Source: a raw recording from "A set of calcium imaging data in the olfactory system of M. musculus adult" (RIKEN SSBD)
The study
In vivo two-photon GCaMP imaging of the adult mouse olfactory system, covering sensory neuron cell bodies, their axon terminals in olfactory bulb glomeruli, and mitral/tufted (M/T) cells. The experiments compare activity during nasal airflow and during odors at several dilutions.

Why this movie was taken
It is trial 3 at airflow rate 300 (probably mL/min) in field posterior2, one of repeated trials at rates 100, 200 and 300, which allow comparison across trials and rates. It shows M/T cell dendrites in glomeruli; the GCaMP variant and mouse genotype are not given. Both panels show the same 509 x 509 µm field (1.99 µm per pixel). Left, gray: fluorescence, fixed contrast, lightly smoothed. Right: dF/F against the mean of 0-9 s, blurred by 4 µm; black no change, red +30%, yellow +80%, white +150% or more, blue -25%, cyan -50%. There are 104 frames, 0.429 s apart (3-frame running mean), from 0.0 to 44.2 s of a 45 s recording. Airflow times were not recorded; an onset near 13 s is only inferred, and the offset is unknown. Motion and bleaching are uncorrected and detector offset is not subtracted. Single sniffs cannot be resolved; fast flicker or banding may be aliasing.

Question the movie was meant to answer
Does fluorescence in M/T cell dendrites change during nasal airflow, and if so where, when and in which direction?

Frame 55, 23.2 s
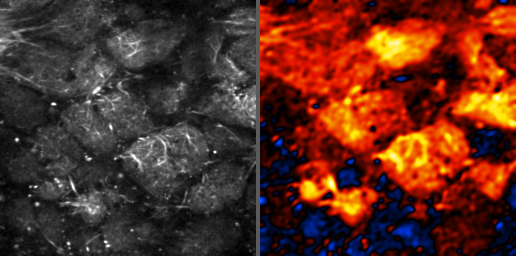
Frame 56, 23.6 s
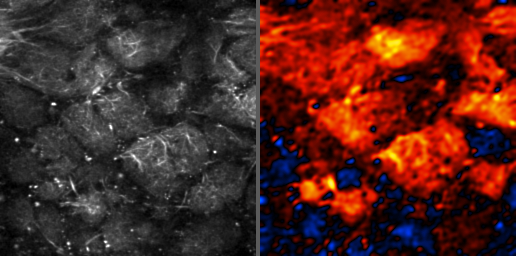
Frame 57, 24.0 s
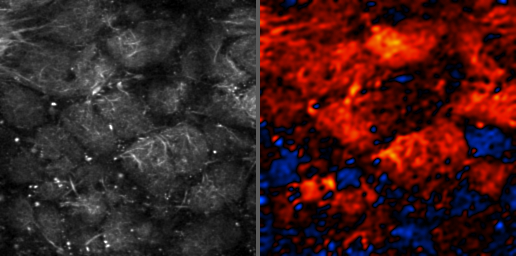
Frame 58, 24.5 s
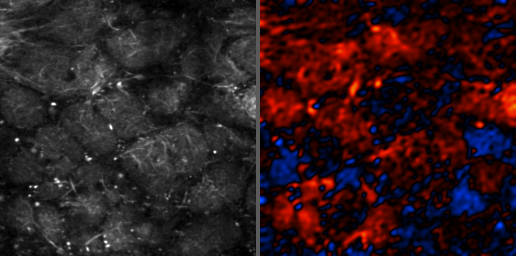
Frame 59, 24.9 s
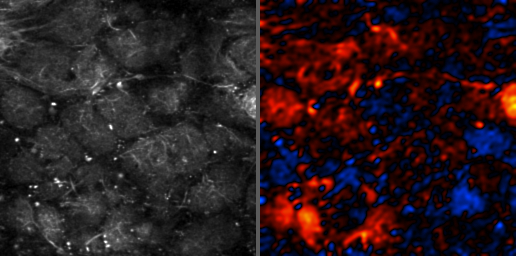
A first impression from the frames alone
A second set of glomeruli switches on as the airflow-driven set switches off, including tufts that were suppressed during airflow. Seen: as the strongly driven tufts lose calcium together (23.2-24.5 s), the left-edge territory climbs from about +3% to +12% by 24.0 s. The inner lower-left tuft goes from below baseline to about +44% at 24.9 s and +56% at 25.7 s, and tissue below the lower cluster goes from about -5% to roughly +35%. The first gains appear within a frame or two of the start of the common fall. My notes record the same places and timing in the other rate-300 trials. Known: GABAergic short-axon and periglomerular cells can inhibit neighbouring glomeruli, and external tufted cells can rebound. Inference: the bulb may carry an airflow-off signal in a distinct group of M/T cells, with release from inhibition as one route. Airflow offset was not recorded, so a late direct stimulus such as a valve odour or changed breathing is also possible.

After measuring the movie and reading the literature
Some glomeruli switch on when airflow seems to stop
In six of six recordings from one imaged field, when a stream of air through a mouse's nose appears to stop, a few smell-processing units in the brain that had been weak, unchanged or dimmed light up for several seconds; why they do so was not tested.

First, what could not be tested. There is no trace of airflow or breathing, duration was not varied, and sensory terminals of these glomeruli were not available. That the event is the end of airflow, and why glomeruli respond to it, are inferences.

What is seen is firm. In the olfactory bulb, mitral/tufted (M/T) dendrites carry the output of each glomerulus. Air excites many glomeruli from about 13 s and they fall together near 24 s. During that fall the inner lower-left tuft rises from about -8% to +43%, the outer tuft to +28%, the patch below the cluster to +27% and the left edge to +20%. In 6 of 6 movies each place exceeds its own largest pre-airflow step, though at rate 100 the left edge and patch do so only slightly, and the patch fails a wider null. Step maps of the four rate-300 trials agree at 0.99-1.00. All come from one field. The reader was wrong that the whole set was suppressed: the left edge and, in the main movie, the outer tuft were not.

The tissue shifts sideways by under one pixel, but equally before and after the step in the main movie, and shifts of that size change these places by 3.6% at most. My earlier simulation was biased and is withdrawn. Focus was not measured. Blur and frame averaging smear the onset, so which signal leads is unresolved.

Release from inhibition fits part of the evidence. The inner tuft is dimmed in all six movies, suppressed boxes rose later in 20 of 21 box-trials at 200 and 300, and in the rate-100 trial the tuft brightens as its driven neighbours adapt. Against it as a full account, only 28 of 107 late-rising box-trials had been suppressed, only 3 of 15 suppressed boxes rose at rate 100, and there the tuft rose by 0.57 although the driven set lost only 0.13 on average. That last comparison is one trial, and one strongly driven glomerulus on the right still fell at that time, so distant inhibition is possible. Nasal input, residual odour, a valve event and resumed breathing also remain open.

The nearest known result is PMC13066794: inverse OFF responses after odour in the same dendrites, with release from inhibition proposed. New here is only the apparent airflow version, and the probable source paper could not be opened.

The decisive test is to vary airflow duration at low flow, record flow and breathing, and image the inner tuft's sensory terminals.

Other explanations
1. OFF input from the nose (sensory neurons recovering from flow, or odour in stagnant air). For: inner rise does not shrink with the lost M/T drive. Against: untested, no terminal movies. About 25%.
2. Valve or odour pulse, or resumed nasal breathing. The record has no trace; nothing here excludes it. About 20%.
3. Lateral motion or focus shift. Against: matched shift before and after the step in the main movie, simulated effect 3.6% at most, steps of 16-65% in the tufts, and movement is smaller at rate 100 where the inner step is as large. Not excluded: axial shift, small bright processes, and the 5-7% steps of the left edge and patch at rate 100. Under 5% for the tufts.
4. Fixed delay from onset. Start is near the common fall in 6 of 6 movies, but duration never varied, so this cannot be tested. About 10%.
5. Projection, averaging or excerpting: single-plane display, no excerpt; the 3-frame mean blurs onset by about 0.4 s and the 4 um blur mixes edges, but neither makes a 0.16-0.65 positive step. A blur of falling bright neighbours would lower, not raise, the signal.
6. Blood volume: too large and local (inference), under 3%.

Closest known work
Nearest: PMC13066794 (opened). OFF responses in M/T glomerular dendrites of awake Thy1-GCaMP6f mice after odour; ON and OFF patterns anticorrelated, suppressed glomeruli active afterwards, release from inhibition proposed. Same: dendrites, inverse pattern, rebound. Left as new: the same kind of response to apparent airflow offset with no odour named, and one comparison across flow rates.
PMC3578271 (opened): juxtaglomerular OFF cells, proved by three odour durations; 2% of responding glomerular regions OFF. Odour, other cells.
PMC11908152 (opened): M/T glomeruli excited or suppressed with odour concentration; no offset passage returned.
PMC3027679 (opened): rat M/T activity at different nasal flow rates, deodorized air and an airflow OFF condition; no glomerular OFF map in the passages read.
PMC13116878 (opened): awake-mouse Twitch-2B imaging of basal glomerular activity and its dependence on airflow (a research paper; I earlier called it a review); no offset response in the passages read.

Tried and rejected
Rejected for the tufts: baseline noise, lateral motion, colour-map artefact.
Withdrawn from my first report: that simulated shift has the wrong sign (biased); that the inner step is larger at rate 100 (the rise is equal to 300 and largest at 200); that it is earlier there (the driven fall is about one frame earlier too, and the trace ramps beforehand); that suppression is not predictive (it is, at 200/300).
Not used: correlation of suppression with late peak (-0.53 to -0.64 at 200/300, -0.20 at 100), since maxima over many frames and overlapping boxes bias it. The right ROI (pre-fall -0.04 to +0.02 at 300) goes further down after the fall in 4 of 4 rate-300 trials, so a slightly dim area need not rise. The right-edge ROI dips then rises again, but its averaged step is at or below zero at 300 in 3 of 4 trials and +0.001 in the fourth; it is not counted as newly switching on there.

